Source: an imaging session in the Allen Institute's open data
# One missing image, unequal answers: VIP interneurons across mouse visual cortex

When a picture fails to appear in a steady train of familiar pictures, the VIP interneurons of visual cortex become strongly active. It is tempting to think of this as an alarm broadcast to the whole visual system. In this mouse, with one patch in each of four visual areas watched at once, it was not. Every VIP cell recorded in primary visual cortex (V1) and the neighbouring lateromedial area (LM) answered the gap. Cells in the anteromedial area (AM) answered faintly. Cells in the anterolateral area (AL) almost ignored it, and responded instead, modestly, when one picture was replaced by another.

The V1 and LM cells also behaved less like alarms than like cells let off a brake. When the pictures stopped for good, they rose along much the same course as in a gap and then stayed up for five minutes. They climbed higher in a gap when the mouse was running and, in V1, late in the hour, when the mouse was also more aroused.

## The cells and the experiment

VIP cells, named for the vasoactive intestinal peptide they make, are inhibitory neurons concentrated in the upper cortex. Other work has shown that they mainly inhibit somatostatin interneurons, which in turn inhibit both pyramidal cells and the VIP cells themselves. Active VIP cells can therefore loosen the inhibition on the local circuit. Running excites them, at least partly through acetylcholine (discussed by Pakan and colleagues, eLife, 2016). High-contrast patterns tend to suppress them while driving their somatostatin rivals (Millman and colleagues, eLife, 2020). In trained mice, novel pictures excite them, whereas familiar pictures suppress them and omitted pictures produce a ramp of activity (Garrett and colleagues, eLife, 2020).

The mouse, a seven-month-old male, had been trained to lick for water whenever a flashed picture changed. It had seen the same eight natural images in 56 earlier sessions, but omissions in only two. This was its first passive session, with the spout withdrawn and nothing to earn. For an hour, images appeared for 0.25 s, separated by 0.5 s of grey. The image changed 352 times and was omitted 195 times. Five minutes of grey came before and after, followed by ten passes of a 30 s film. The mouse ran on a disc for a little over half of the hour.

Two-photon imaging followed the calcium indicator GCaMP6f about 11 times a second, at two depths per area, 156 to 297 µm below the surface. After eight possible duplicates between depths were set aside, 74 cells remained: 30 in V1, 14 in LM, 19 in AL and 11 in AM. About half of those in V1 were faint, and some may be branches rather than cell bodies. Activity is given as percent fluorescence above a cell's resting level, a scale that understates faint cells, and a response as the rise on that scale. All measurements come from this one session, and the mechanisms offered are interpretations.

## V1 and LM fill the gap, and AL barely notices

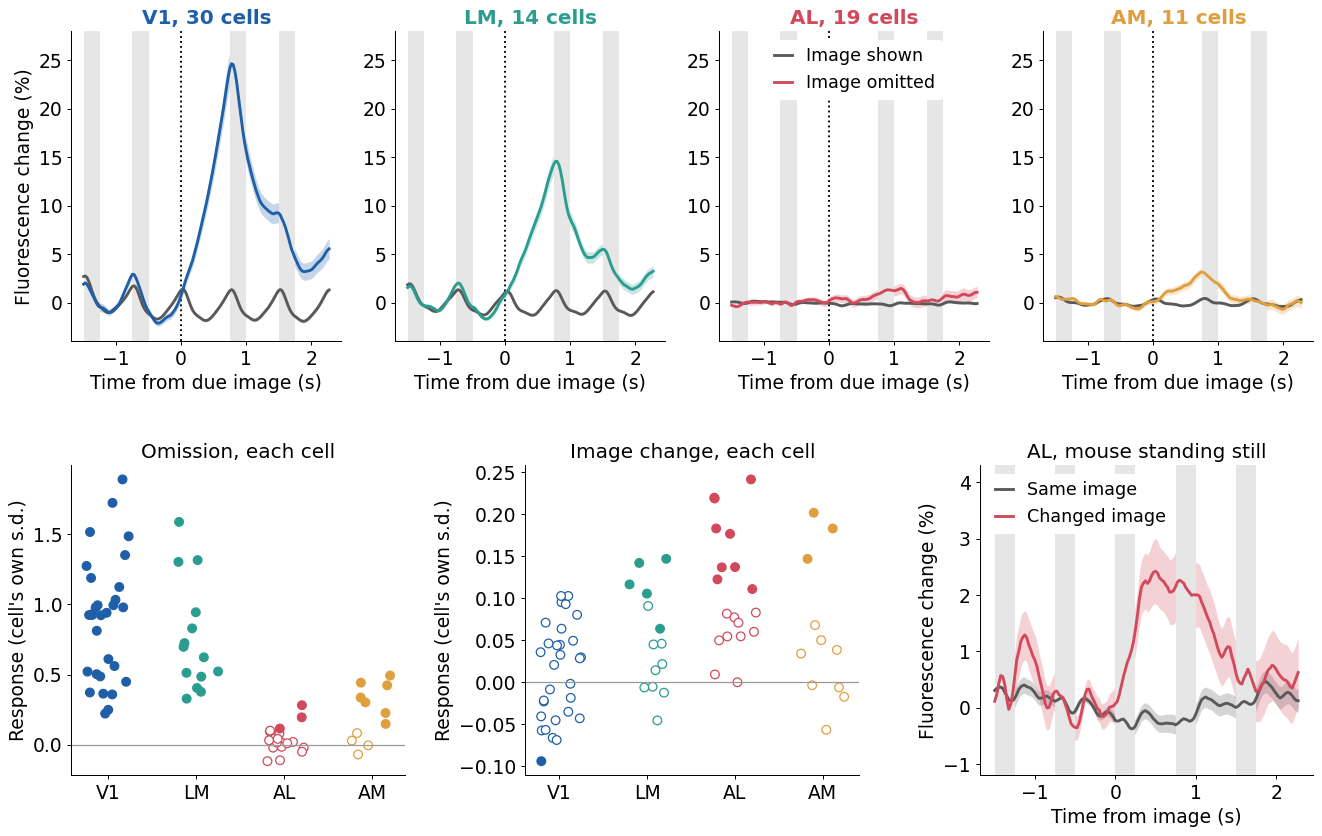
*Top: mean activity around an omitted image; grey bars mark images. Bottom left and middle: single cells, filled where the response differed from chance; note the different scales. Bottom right: AL cells at an image change.*

V1 and LM cells ran in counterpoint to the pictures. They climbed during each grey interval and turned downward within about 0.1 s of the next image. Of their 44 cells, 39 followed this rhythm, and all but one of those peaked close to image onset. When an image was omitted, the climb simply went on. Firing in V1, as inferred from the calcium signal, reached about eight times its usual pre-image level, then fell by 90% within 0.2 s of the picture's return.

All 30 V1 cells and all 14 LM cells responded to omissions, by an average of 21% and 12% late in the gap. A few very strong cells lift these averages; the median cell gave 12% and 7%. In AM, 7 of 11 cells responded, and the area averaged under 3%. In AL only 3 of 19 did, and the area averaged 0.6%. Relative to each cell's own fluctuations, the median response was 0.93 standard deviations in V1, 0.66 in LM, 0.23 in AM and 0.02 in AL. The split held at both depths.

The AL cells were neither silent nor badly imaged. Their signals typically stood further above the noise than those in V1. Among the clearest cells, 22 of 22 in V1 and LM responded, against 3 of 13 in AL. Removing all the glow of the surrounding tissue hardly changed the counts. Nor were the AL cells blind, since 12 of the 19 distinguished between images. What they lacked was a common rhythm. Six of them peaked 0.34 to 0.46 s after image onset, just when V1 cells were at their lowest.

The simplest reading is that a cell can only rebound in a gap if the pictures have been holding it down, and that in this patch of AL they were not. That was unexpected. Similar omission responses in V1 and LM have been reported (Najafi and colleagues, iScience, 2025), but Garrett and colleagues also saw no major difference between V1 and AL in mice performing the task. Passive viewing could explain the discrepancy. So could the particular part of the screen that this one patch of AL was viewing.

## AL cells respond to a change of picture

For image changes, V1 and AL swapped places. Nine of the 19 AL cells responded more to a changed image than to a repeated one, and none responded less. Five of 14 cells in LM and 3 of 11 in AM also responded more, but hardly any in V1. The AL response averaged 1.8%, against 0.8% in LM, 0.6% in AM and 0.1% in V1. V1's flat average hides a 6% rise for one incoming picture and a 4% fall for another.

The AL response reached half height in under 0.2 s and lasted about a second. It was small, roughly a twelfth of V1's omission response, and much clearer for four of the eight images than for the rest. With all surrounding glow removed it averaged 1.4%, but only four cells exceeded chance.

Even without reward, the running mouse slowed slightly at a change, by 0.7 cm/s, and its brain shifted a little under the microscope. But the AL response was at least as large when the mouse stood still (2.3%, against 1.3% while running), when neither speed nor brain position changed.

A plausible mechanism is that a new picture recruits excitatory inputs that have not been tired by repetition, and that in AL this excitation outweighs the accompanying inhibition. A remnant of the learned link between change and reward is also possible, and this session cannot separate the two.

## Running multiplies the gap response

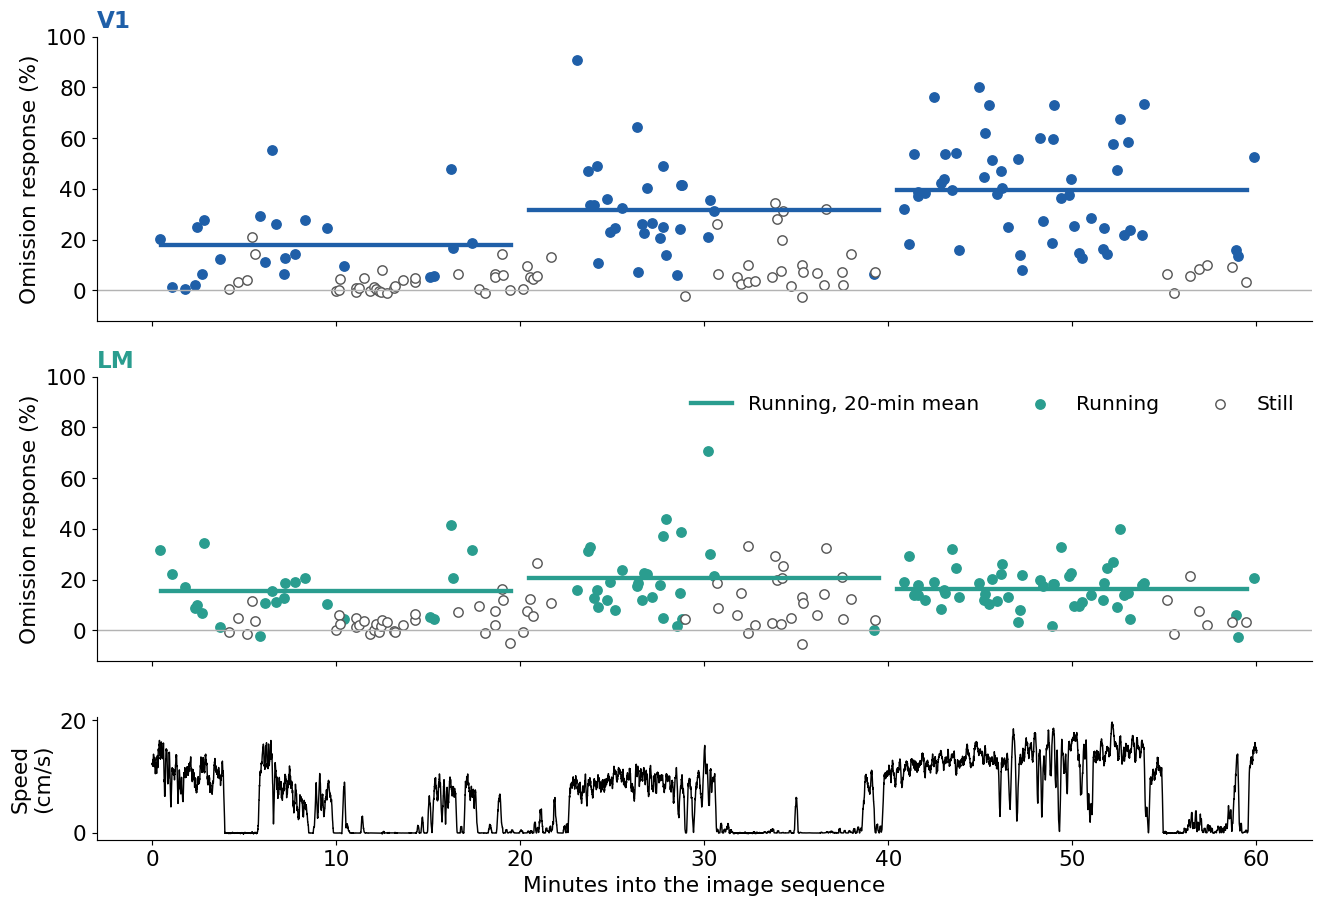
*Each dot is the mean response of an area's cells to one omission. Running speed is shown below.*

The same gap produced very different responses depending on what the mouse was doing. V1 cells rose by 33% in the 102 omissions during running and by 7% in the 70 during stillness, about a fivefold difference. LM cells rose by 17% and 7.5%, a little over twofold. The response was larger during running in 38 of the 44 cells, and both areas showed the difference in every third of the hour. The resting responses, though small, were unmistakable, so the response is not a by-product of running.

Running by itself also raised activity: 41 of the 74 cells followed speed and four opposed it, three of them in AL. Yet sensitivity to running did not make a cell a gap detector. AM's mean activity followed speed as closely as V1's (correlations of 0.54 and 0.53, against 0.32 in LM and 0.19 in AL) while barely responding to omissions.

A large gap response therefore seems to need two ingredients. Running probably supplies a steady excitation, and the gap removes an inhibition that was masking it. The pupil was wider during running, so locomotion and the arousal that accompanies it cannot be cleanly separated.

## In V1 the response grows through the hour

A surprise signal might be expected to fade over 195 unrewarded omissions. In V1 it did the opposite. During running, the response averaged 18% in the first twenty minutes, 32% in the second and 40% in the third. It grew in 27 of the 30 cells, though two supplied nearly half of the increase. LM, recorded at the same moments, gave 16%, 20% and 16%. Resting fluorescence in V1 held steady, and so, roughly, did its overall activity during running (23%, 28% and 25%).

The mouse's state changed too. Its pupil widened by about 7% between the first two periods, and it sped up from 9 to 14 cm/s in the third. With speed and pupil size allowed for, a rise of about 16 percentage points per hour remained, but this is at the edge of chance, and the pupil was hard to measure during late running. Rising arousal may therefore explain much of the growth, although it would have to act more on V1 than on LM. Another guess is that prolonged stimulation slowly raises the excitability of V1's VIP cells, which shows only when the pictures pause.

Rarity, meanwhile, counted for nothing measurable. An omission after a long unbroken series evoked no more than one that closely followed another.

## Neighbouring cells share a favourite picture

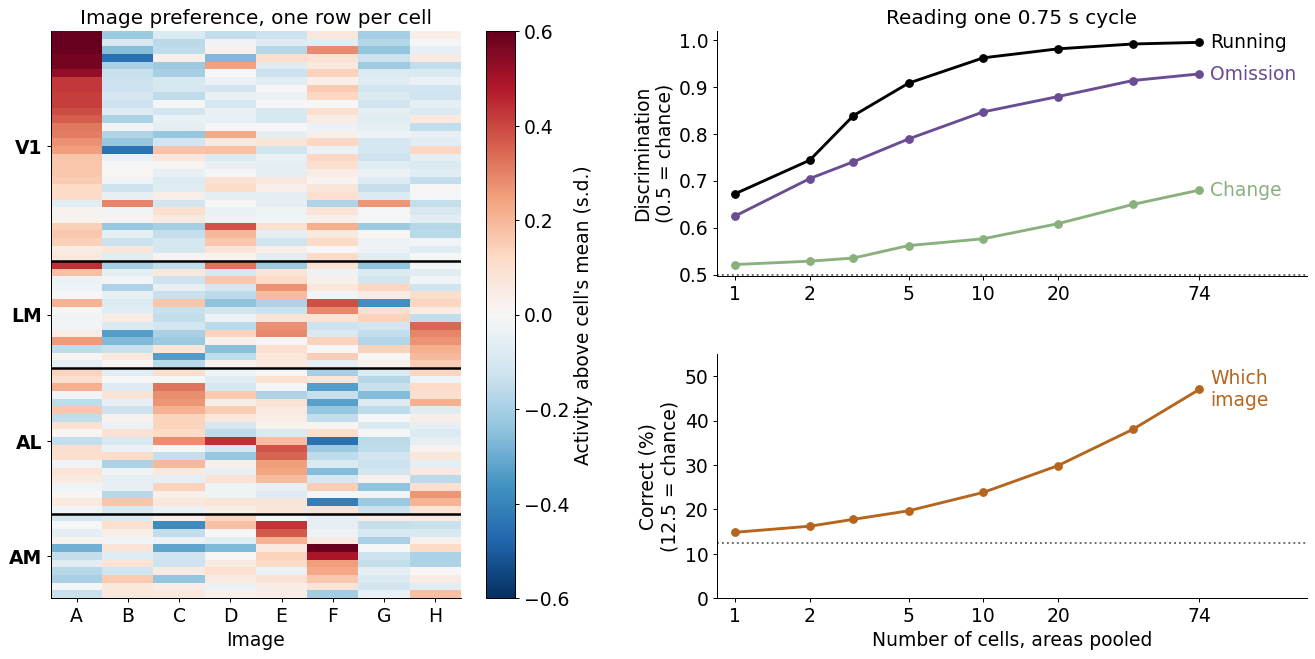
*Left: each cell's activity during the eight images, lettered arbitrarily, with running, pupil and time allowed for. Right: how well randomly chosen cells report events in held-out stretches of the session.*

Although pictures mostly suppressed these cells, it mattered which picture was being shown. In 52 of the 74 cells, activity depended on the image, which typically accounted for about a tenth of the variation from one series of repeats to the next. In V1, neighbours agreed to a striking degree. Of its 25 selective cells, 20 were most active during the same image, A. During running, V1 activity averaged 37% with that image and 21% with the others. The other areas chose differently. Five of eight selective AM cells preferred image F, four of seven LM cells preferred H, and AL cells mostly divided between C and E.

Since the areas disagreed, the favourite is unlikely to be simply a picture that excited the mouse, and running speed did not differ between images. V1's consensus also survived full removal of the surrounding glow. Even image A pushed V1 activity down at each flash, though by the least of the eight.

Preferences were fairly stable. A selective cell's profile across the images correlated at a median of 0.79 between the two half-hours, and 29 of the 52 kept exactly the same favourite. The omission response, in contrast, did not detectably depend on which picture had gone missing in any V1 or LM cell.

VIP cells in one patch probably pool the same local circuit, and so report how strongly their shared part of the picture engages inhibition. On this guess, image A has little contrast where the V1 patch was looking. Neither the pictures nor receptive fields were available to check.

## A few cells report running, but many are needed for the picture

Five cells drawn at random from the four areas distinguished running from stillness with a score of 0.91, where 0.5 is chance and 1 is perfect, using a single image cycle. Five V1 cells or five LM cells detected an omission at 0.83, five AL cells at 0.55, and all 74 cells at 0.93. The mouse's speed, pupil and brain motion together managed only 0.55.

Image identity was spread more thinly. Five cells named the image on 20% of flashes, twenty cells on 30% and all 74 on 47%, against a chance level of 12.5%. Accuracy was 58% during running and 28% during stillness.

Changes were hardest to read, at 0.68 with every cell. AL alone reached 0.58, no better than the other areas, so its consistent average response does not make it a useful detector of single changes. A neuron receiving a handful of VIP inputs would learn mostly about the animal's state and, in V1 and LM, about whether the screen was empty. Broad drives probably dominate these cells, with image tuning a small modulation on top.

## When the pictures end, the gap response does not

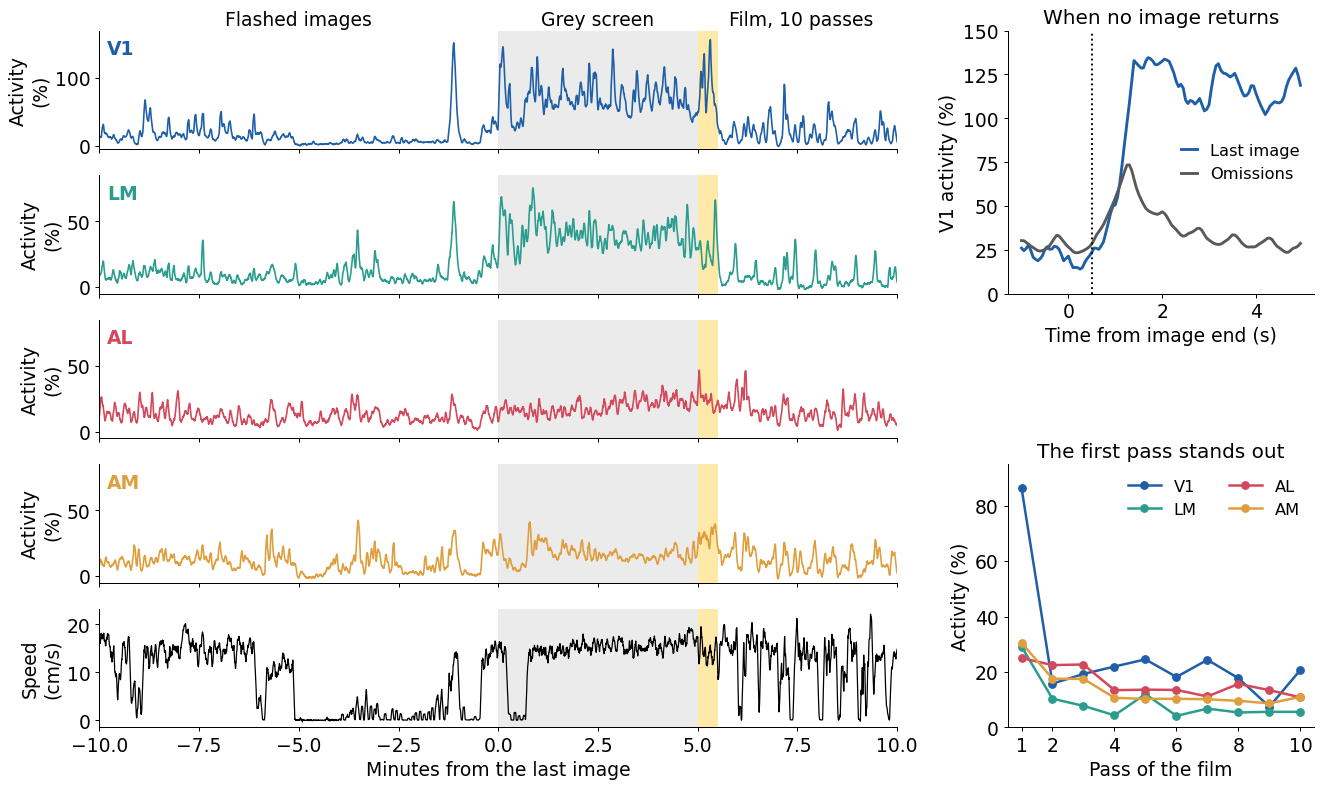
*Left: the last twenty minutes, with the film's first pass in yellow. Upper right: V1 after the final image, compared with late omissions during running; the dotted line marks when the next image was due. Lower right: mean activity on each pass of the film.*

The end of the sequence was in effect an omission that never finished. For the first second, V1 cells followed roughly their usual ramp. With no picture to interrupt them, they reached 130% at 1.5 s after the last image, whereas late omissions were cut off at 73%. The mouse was running throughout this transition.

The cells then settled on a high, fluctuating plateau. During running, V1 averaged 74% on the grey screen against 25% in the preceding twenty minutes of pictures, and LM averaged 41% against 11%. Activity was higher in 42 of their 44 cells, and the difference remained when the mouse briefly stood still (39% against 5% in V1). In the fifth minute, long after any picture could have been expected, V1 still stood at 67% and LM at 40%. AL and AM gained only about five percentage points. The areas that filled a one-second gap were the ones that filled a five-minute one.

This is the session's best evidence that the omission response is largely a release from suppression. It agrees with electrical recordings in which visual cortical neurons ramp through an omission without marking the moment the image was due (Nitzan and Buzsáki, Science Advances, 2025). Somatostatin cells are the likely brake, though none were recorded here.

Release is not the whole story. On the grey screen before the pictures, V1 averaged 53% and LM 29%, but activity halved over five minutes of running, from 85% to 42% in V1. The first two minutes of pictures then lowered V1 to 27% but did not lower LM, which sank only afterwards. And the brake could be overridden: about a minute before the pictures ended, V1 surged to some 150% during one short run.

## The film drives V1 once

If visual stimulation always suppressed these cells, the film should have ended the plateau at once. Instead V1 activity rose from 67% to 87% for the first 30 s pass, fell to 16% on the second and never again averaged more than 25%. All 30 V1 cells dropped between the first two passes. AM also rose, to 31%, before falling to 18%. LM only stepped down, from 40% on grey to 29% and then 10%. The first pass was the strongest of the ten in 52 of the 55 cells in these three areas, but in only 3 of the 19 in AL.

Running and pupil size do not explain the collapse. The mouse ran at 14 cm/s on the first pass and 16 cm/s on the second, and pupil diameter differed by only 2 to 3%. Nor was V1's first pass a fading remnant of the plateau, since it included fresh surges above 170%, about 9 and 18 s in. On later passes, with running allowed for, 48 of the 74 cells were tied to particular moments in the film, most reliably in LM.

The pattern resembles the known switch of VIP cells from excitation by novel pictures to suppression by familiar ones, compressed here into half a minute. The mouse had probably seen this film on earlier days, so what mattered may have been that it was not recent. This happened only once in the session, and inhibition that rebuilds slowly after five minutes of grey could also produce it.

## What this suggests about the circuit

In this mouse, VIP cells in V1 and LM were most active when the animal was moving and the screen was empty, and V1's also on one occasion when it offered something not lately seen. If they disinhibit their neighbours as other work indicates, they would raise cortical sensitivity at those times and withdraw that help from repeated input. Running reached all four areas, but the balance between visual suppression and excitation differed between them. Whether AL's different balance belongs to the area, to passive viewing or to this one patch of cortex is the main question the session leaves open.

